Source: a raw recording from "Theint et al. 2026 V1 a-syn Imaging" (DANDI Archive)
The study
The authors inject primary visual cortex (V1) of Thy1-jRGECO1a mice with alpha-synuclein pre-formed fibrils, which seed aggregates like those in Lewy body dementias, or with a control solution. They image the awake mice through a cranial window over the following months to ask how this affects spontaneous and visually evoked activity.

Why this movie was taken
It is one of many recordings, not chosen for its content, and may be uneventful. The head-fixed mouse views gratings 5 months after injection; the file does not say which injection it got. Two-photon imaging of upper-layer V1 shows jRGECO1a, a red calcium indicator that brightens when neurons and their processes fire; it does not report aggregates. Left: fluorescence. Right: the same field as dF/F against each pixel's 30th percentile in this clip, 0% black to +76% white; faint flickering grain is photon noise. By protocol, gratings in one of 8 directions last 1 s, with 3 s of gray between; onsets and directions are not in the file. The 150 frames span 0 to 59.6 s, each averaging 4 raw frames (10 Hz), so about 0.4 s apart. Pixels are 1.1 µm. Frames are aligned and smoothed; motion in depth and bleaching are uncorrected. The view may be rotated or mirrored.

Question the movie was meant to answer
Which cells or processes, if any, change in calcium signal while gratings are shown, when, and how strongly?

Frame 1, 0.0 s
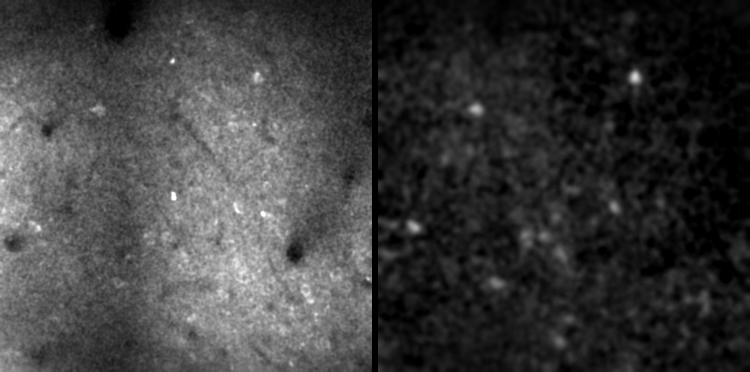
This is upper-layer visual cortex, where Thy1-driven jRGECO1a labels mainly excitatory pyramidal neurons. Their cell bodies sit in a dense felt of dendrites and axons, the neuropil, which supplies most of the diffuse fluorescence; blood vessels carry no indicator and appear as dark holes and streaks. When a neuron spikes, calcium enters through voltage-gated channels and jRGECO1a brightens quickly. In V1 of Thy1-jRGECO1a mice the signal then halves in about 0.11-0.18 s [PMC6181368], so a cell still bright one or two frames later has probably kept spiking. In healthy mouse V1, each grating direction recruits a sparse, tuned subset of cells, on top of spontaneous and arousal-linked firing. The experiment asks whether alpha-synuclein seeding alters that balance; this animal's injection is unknown.

At the start, activity is sparse. A few soma-sized spots stand above baseline, strongest in one neuron that is also bright in raw fluorescence, with weaker ones scattered across the field, including one beside a vessel. Most other cells, including ring-shaped somata with indicator-poor nuclei, are near baseline. The neuropil is only faintly and unevenly raised, so there is no population-wide event. Several of the brightest compact spots show little dF/F. They are probably deposits of unresponsive indicator, such as jRGECO1a forms in lysosomes [PMC4846379], or autofluorescence, rather than firing cells. One frame cannot separate visual from spontaneous activity.

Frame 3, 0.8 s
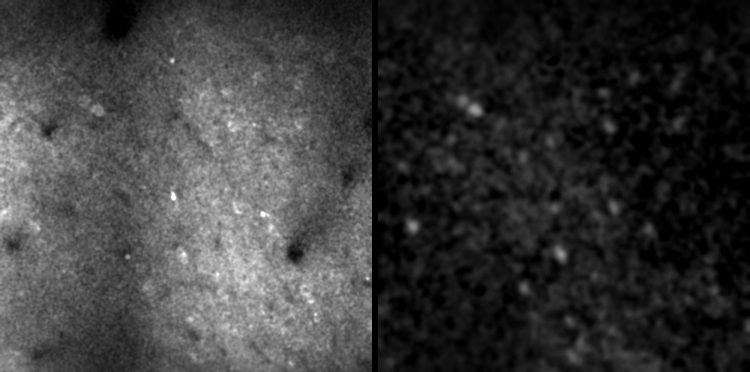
Activity stays sparse but passes between individual neurons, as expected if each fires its own short burst rather than joining a population event. The neuron that was strongest falls to a faint signal within 0.4 s and is near baseline by 0.8 s, which is what jRGECO1a's fast decay allows once a burst ends. The neuron that was already active at upper left stays raised, so it probably keeps spiking, and an adjacent soma joins it by 0.4 s. A cell below the field's centre, faint at first, brightens by 0.4 s and remains elevated.

The cell beside the vessel fades almost completely and returns within 0.8 s, long enough for its calcium signal to decay and for a second burst to follow. The neuropil dips only slightly at 0.4 s, from about 8% to 3% above baseline, while other somata brighten in the same frame, so the dip is probably a small fluctuation in shared activity rather than a change of focus. With no coordinated rise, nothing here marks a grating onset.

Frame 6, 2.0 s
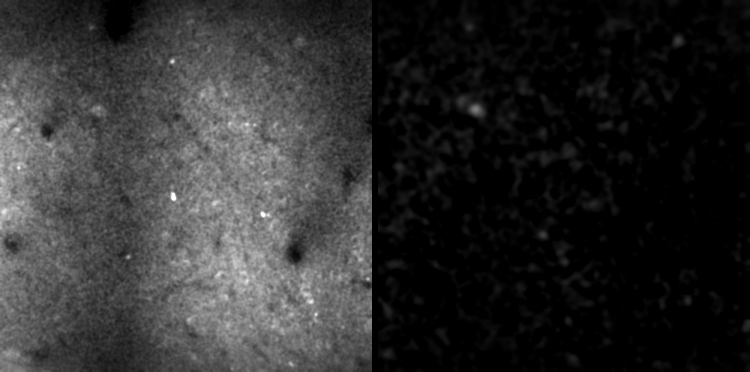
Activity falls back to baseline by 2.0 s, after one more brief round of scattered firing. At 1.2 s a different small set of neurons brightens: a few in the upper right, one beside the right-hand vessel and one near the lower edge, over neuropil raised by about 9%. These were probably short bursts, because most are gone or barely visible 0.4 s later, when the neuropil also drops to baseline, most on the lower and right side.

The indicator loses most of its signal within one 0.4 s frame interval after spiking stops, so this shared fall needs no explanation beyond cells and their processes going quiet together. The vessels and the stable bright deposits do not lose contrast, which gives no support to a shift in focus. The upper-left neuron stays elevated through it, which makes sustained firing its likeliest explanation. Its neighbour weakens at 1.2 s, returns at 1.6 s and fades again, as expected of separate short bursts. The 1.2 s rise is too sparse and brief to identify as a grating response.

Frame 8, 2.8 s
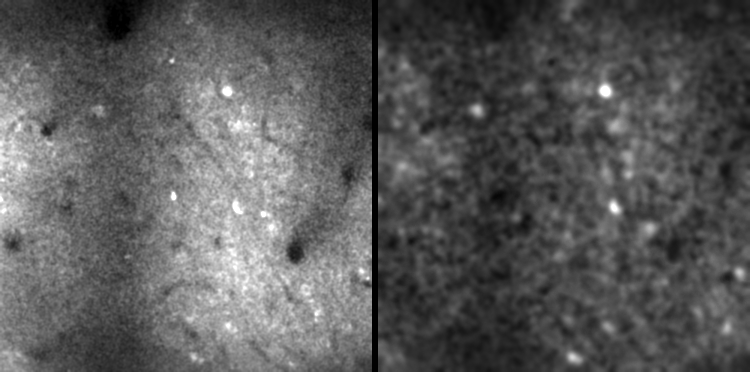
The local network becomes more active together, the first field-wide rise so far. At 2.4 s the neuropil lifts slightly and a ring-shaped soma near the large right-hand vessel brightens. By 2.8 s the neuropil is clearly raised over most of the field, by about 23% on average, and two neurons stand far above it, one in the upper part and one near the centre. Both were near baseline 0.4 s earlier, so each probably fired a strong burst of spikes. The cell near the vessel stays raised, weaker somata or processes brighten between and around these cells and near the lower and right edges, and the upper-left neuron remains active.

Shared visual drive could produce this pattern of few strong cells over broad neuropil activation, since neuropil sums many axons and dendrites; in other V1 imaging, neuropil follows moving gratings more reliably than single somata do [PMC5519560]. Arousal or movement could also raise the whole network. A depth shift is not needed to explain the rise, because the indicator-free vessels keep their contrast while the neurites brighten. Without stimulus times, a grating response remains only a possibility.

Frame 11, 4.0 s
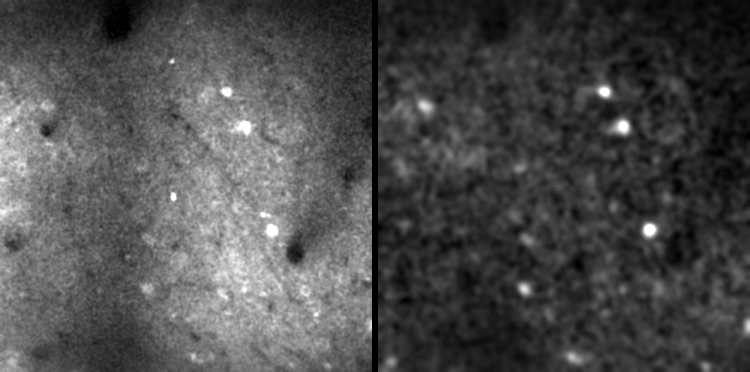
The network event peaks at 3.2 s and then drains gradually, leaving a few neurons strongly active. At the peak the neuropil is raised by about 31% across most of the field, and several more somata light up, including one near the centre and the one beside the large right-hand vessel. By 4.0 s the neuropil has fallen to about half its peak, still roughly 16% above baseline. The first central neuron also fades stepwise over about 0.8 s. Both declines are slower than jRGECO1a itself, so firing probably wanes rather than stopping at once.

The vessel-side neuron, the upper neuron and a spot just below it stay high, some at the display's +76% ceiling, so they probably kept spiking. That spot is elongated at first, then its right part dominates, perhaps two adjacent cells. A lower neuron brightens while the neuropil falls, which a uniform focus shift would not explain. At upper left the long-active neuron fades, while another, just above a small vessel, joins at the peak and stays high.

An event of this length fits a grating response, but also arousal.

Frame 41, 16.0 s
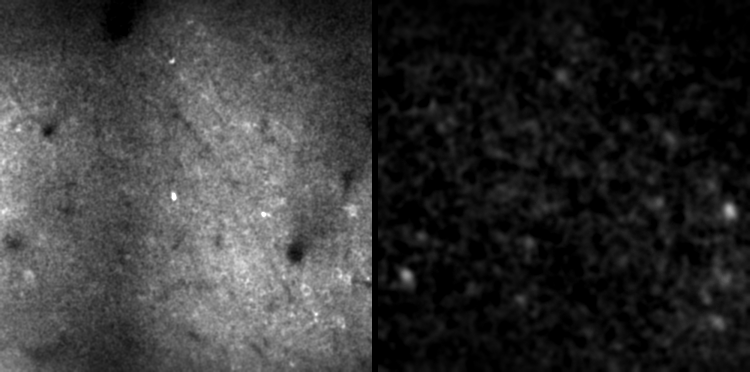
The network does not simply go quiet: the population is activated again and again at a regular interval. Neuropil rises begin near 6.8, 10.8 and 14.8 s, peaking about 17%, 16% and 12% above baseline. With the 2.8 s event that makes four onsets spaced 4 s apart, the protocol's grating cycle, so visual drive is now the likelier cause. A shorter rise at 9.2 s falls between them, and near 10 s almost every cell and the neuropil are silent.

Each wave recruits a different set of neurons. Near 7.6 s an upper-left neuron and several lower cells brighten. At 10.8 s a neuron at the left edge starts firing strongly and stays high until about 12.4 s, far longer than indicator decay, so it probably spiked throughout. At 14.8-15.6 s a neuron above the large right-hand vessel and one at upper right are active, then cells toward the right join; at 16.0 s a right-edge cell persists and a lower-left one appears. Such turnover is expected if successive gratings differ in direction.

The cells that dominated at 4.0 s fade, the one below the upper neuron more slowly, while the compact deposits stay bright throughout.

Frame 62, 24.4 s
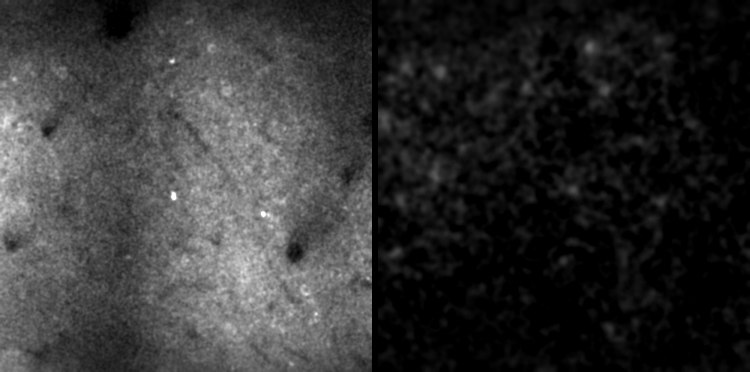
The local network is activated twice more on the 4-s cycle, the second time almost as strongly as at 3.2 s. At 19.2-19.6 s the neuropil rises by about 15% and the upper neuron that led the 2.8 s event fires strongly again, 16 s or four cycles after its first burst; it is fading at 20.4 s while nearly the whole field sinks to the quiet floor by 20.8 s. At 21.6-22.0 s scattered cells fire, including a strong one at the right edge.

The neuropil then rises abruptly at 22.8 s and stays about 28% above baseline at 23.2 s, while vessels remain darker, as expected for signal carried by neurites. A ring-shaped soma low in the field flares and fades by 24.4 s. The neuron just above the small left vessel, already active at 21.6 s, surges again, and the upper-left neuron of 7.6 s returns at 23.6 s, again four cycles on.

By 24.0 s the neuropil is only about 5% above baseline. That fall is compatible with the indicator's fast decay and needs no refocusing. Six onsets at 4-s spacing, with some cells returning every fourth, favour visual drive over arousal alone.

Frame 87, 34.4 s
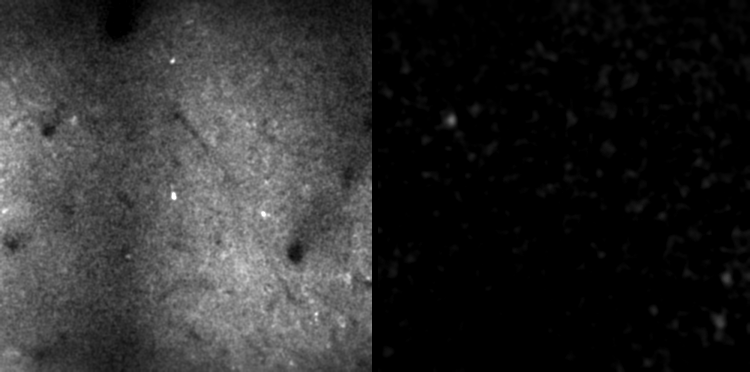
The network goes through a strong off-cycle burst and two weaker on-cycle activations, then settles into near-silence. At 25.2-25.6 s the neuropil rises by about 17% and many somata flare, including two to the right of the large vessel, some ring-shaped; this begins 2.4 s after the 22.8 s onset, when the screen should be gray. It could be a delayed rebound after the grating or spontaneous, arousal-linked firing.

From 26.8 to 28.0 s the left-edge neuron fires strongly again, 16 s after its 10.8 s burst, over neuropil raised by only 9%. At 30.8 s the neuropil rises again and a right-edge neuron flares, then nearly vanishes by 31.2 s, as jRGECO1a allows after one burst. The upper-right neuron active in the 14.8 s wave is brightest instead, again four cycles later. These returns support tuned visual responses; the weak 32.0 s rebound does not fit the rhythm. A right-side cell brightens at 32.8 s.

Another neuron, some 30 µm to the right of the small left vessel and distinct from the one just above it, is active at 28.8-30.8 s and again at 34.4 s amid quiet neuropil, probably firing independently of the population.

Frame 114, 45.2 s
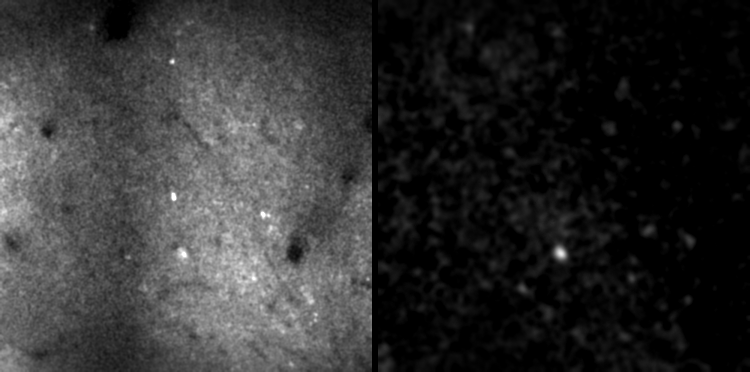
The network is activated three more times at 4-s spacing, by a different set of neurons each time. Near 34.8-35.6 s the neuropil rises by about 12% and the upper neuron of 2.8 and 19.2 s fires strongly again, with a right-edge cell. At 39.2-39.6 s it rises similarly as the upper-left neuron of 7.6 and 23.6 s returns; that cell is already bright at 38.8 s. After near-silence at 41.6 s, neuropil is up from 42.4 to 43.6 s: the right-edge neuron peaks and fades, the left-edge neuron of 10.8 and 26.8 s flares by 43.2 s and the one beside the large right-hand vessel by 43.6 s. Cells returning every fourth cycle are strong evidence for visual drive, probably reflecting repeated grating orientations.

The neuropil collapses by 44.0 s, within the range of jRGECO1a decay, so firing probably stopped abruptly; the stable deposits do not dim relative to their surroundings, as they should with lost focus. The vessel-side neuron is still faintly visible at 45.2 s. A neuron below the field's centre, apparently the one active at 0.4-0.8 s, surges at 45.2 s after the population event, perhaps a delayed rebound or a spontaneous burst.

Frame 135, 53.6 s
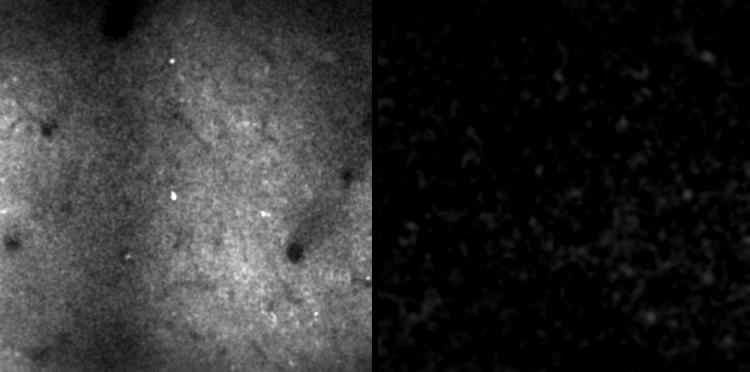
The network produces two more population activations on the 4-s cycle, with a smaller rise between them, and returns to near-silence by 52.8 s. The central neuron of 45.2 s remains intermittently active until about 47 s. At 46.8 s the neuropil begins to rise, reaching about 10%, and the upper-right neuron of 14.8 and 31.2 s is the brightest cell, once more four cycles later. At 49.2-49.6 s a soma just above and to the right of the central neuron is strong over neuropil raised by 4-7%. It fades to a faint spot by 50.0 s, which the indicator's fast decay permits.

From 50.8 s the upper neuron fires strongly for the fourth time at a 16-s interval. At 51.6 s the neuropil peaks near 17% and a second strong neuron joins below it, with a weaker, broader patch between them. All three dim at 52.0 s and are lost by 52.8 s. Staggered recruitment suggests separate bursts within shared drive.

Both main onsets keep the 4-s spacing. The 49.2 s rise comes 2.4 s after one of them, like those at 9.2 and 25.2 s, so it may be a delayed second phase of the response or spontaneous firing.

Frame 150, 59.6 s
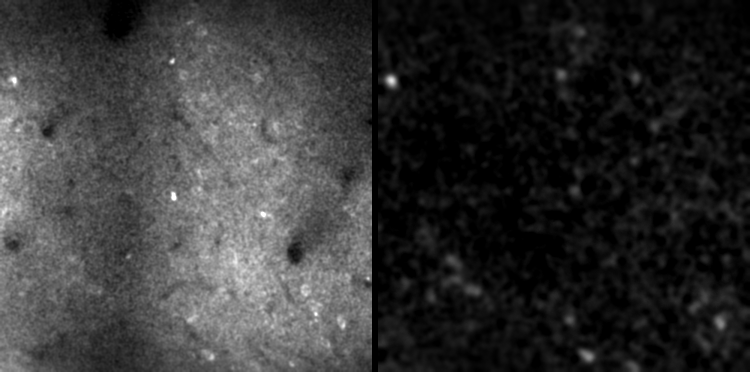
The network goes through two broad activations, then answers the last cycle with only a few neurons. From 54.4 s the neuropil rises to about 16% at 55.2 s, keeping the 4-s rhythm, and several somata brighten, including one just below the small left vessel and the upper-left neuron of 7.6, 23.6 and 39.2 s. By 56.0 s the field is back at its quiet floor, a fall the indicator's fast decay allows, while those two cells and one on the upper side stay faintly visible.

Neuropil surges again at 57.2 s, to about 17%, and drains by 58.0 s. An upper neuron flares at 57.6 s, as the neuropil falls, while a right-edge neuron is active on and off from 56.8 to 59.2 s, implying repeated spiking. This surge falls during the expected gray screen, 2.4 s after the 54.8 s cycle, like the rises at 9.2, 25.2 and 49.2 s. It does not argue against visual drive; it may be a delayed rebound, or arousal-linked firing that happens to fall there.

At 58.8 s the left-edge neuron fires strongly, 16 s after its previous burst, and stays bright to the end. The neuropil reaches only 3-4%, so this cell's response does not depend on a large population event. A central neuron flares at 59.2 s and fades, and lower cells brighten.

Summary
Pyramidal neurons in this patch of V1 fire sparse bursts, and their calcium entry brightens jRGECO1a over a neuropil that pools many axons and dendrites. At first (0-2 s) only scattered cells fired. From 2.8 s the neuropil rises every 4 s through 54.8 s, matching the grating cycle, each rise lasting roughly 1-1.5 s; at 58.8 s it barely rises, although the left-edge neuron fires strongly. Different cycles recruit different somata, and the population pattern returns every fourth cycle, so much of the activity is probably visually driven and tuned. Stable compact spots are probably not firing cells.

Some activity falls elsewhere in the cycle: the upper-left neuron's sustained signal at the start, a central neuron at 45.2 s, and neuropil rises at 9.2, 25.2, 49.2 and 57.2 s, each 2.4 s after a cycle begins. Abrupt falls fit the indicator, which halves in about 0.11-0.18 s in such mice [PMC6181368].

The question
Largely answered for population timing and for several cells. Field-averaged neuropil rises by about 31% at 3.2 s and 28% at 23 s, 9-17% in other cycles and 3-4% in the last. Candidate grating-responsive neurons, each recurring every 16 s, are the upper neuron (2.8, 19.2, 34.8, 50.8 s), the upper-left one (about 7.6, 23.6, 39.2, 55.6 s), the left-edge one (10.8, 26.8, 42.8, 58.8 s) and, less selectively, the upper-right one (14.8, 31.2, 46.8 s). Their strongest bursts stand about 40-60% above the local neuropil, some at the display ceiling. A 4-s rhythm also dominates another grating recording of this mouse and those of two other mice, but not this mouse's black-screen recording. Stray monitor light is an unlikely main cause, because the largest vessel stays dark and somata respond selectively. Without onset times, directions and behaviour records, I cannot assign directions, measure tuning or exclude arousal, or say anything about alpha-synuclein.

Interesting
1. Population patterns resemble each other 16 and 32 s apart, but not at the other multiples of 4 s up to 32 s, far beyond what shuffled cycles give. If directions advance in 45° steps, 16 s separates opposite directions of one orientation, so these cells would be tuned to orientation more than direction. The left-edge neuron's weaker responses one cycle earlier fit broad tuning. The recurrence is firm, the tuning likely; the stimulus log would test it.

2. Neuropil often collapses within 0.4 s, as at 44.0 and 56.0 s. Stable deposits gain rather than lose contrast at such falls, unlike a loss of focus, so abrupt quieting of neurites is the simplest reading; some depth motion or blood-volume change cannot be excluded. A calcium-insensitive label would settle it.

3. A second rise tends to come about 2.4 s after each cycle begins, strongest at 25.2 and 57.2 s, with no repeating set of cells. Awake mouse V1 can reactivate late after a flashed grating [PMC4537103], but this bump is modest on average and not clear in the other recordings, so arousal remains possible. Repeated trials with pupil and running records would tell.

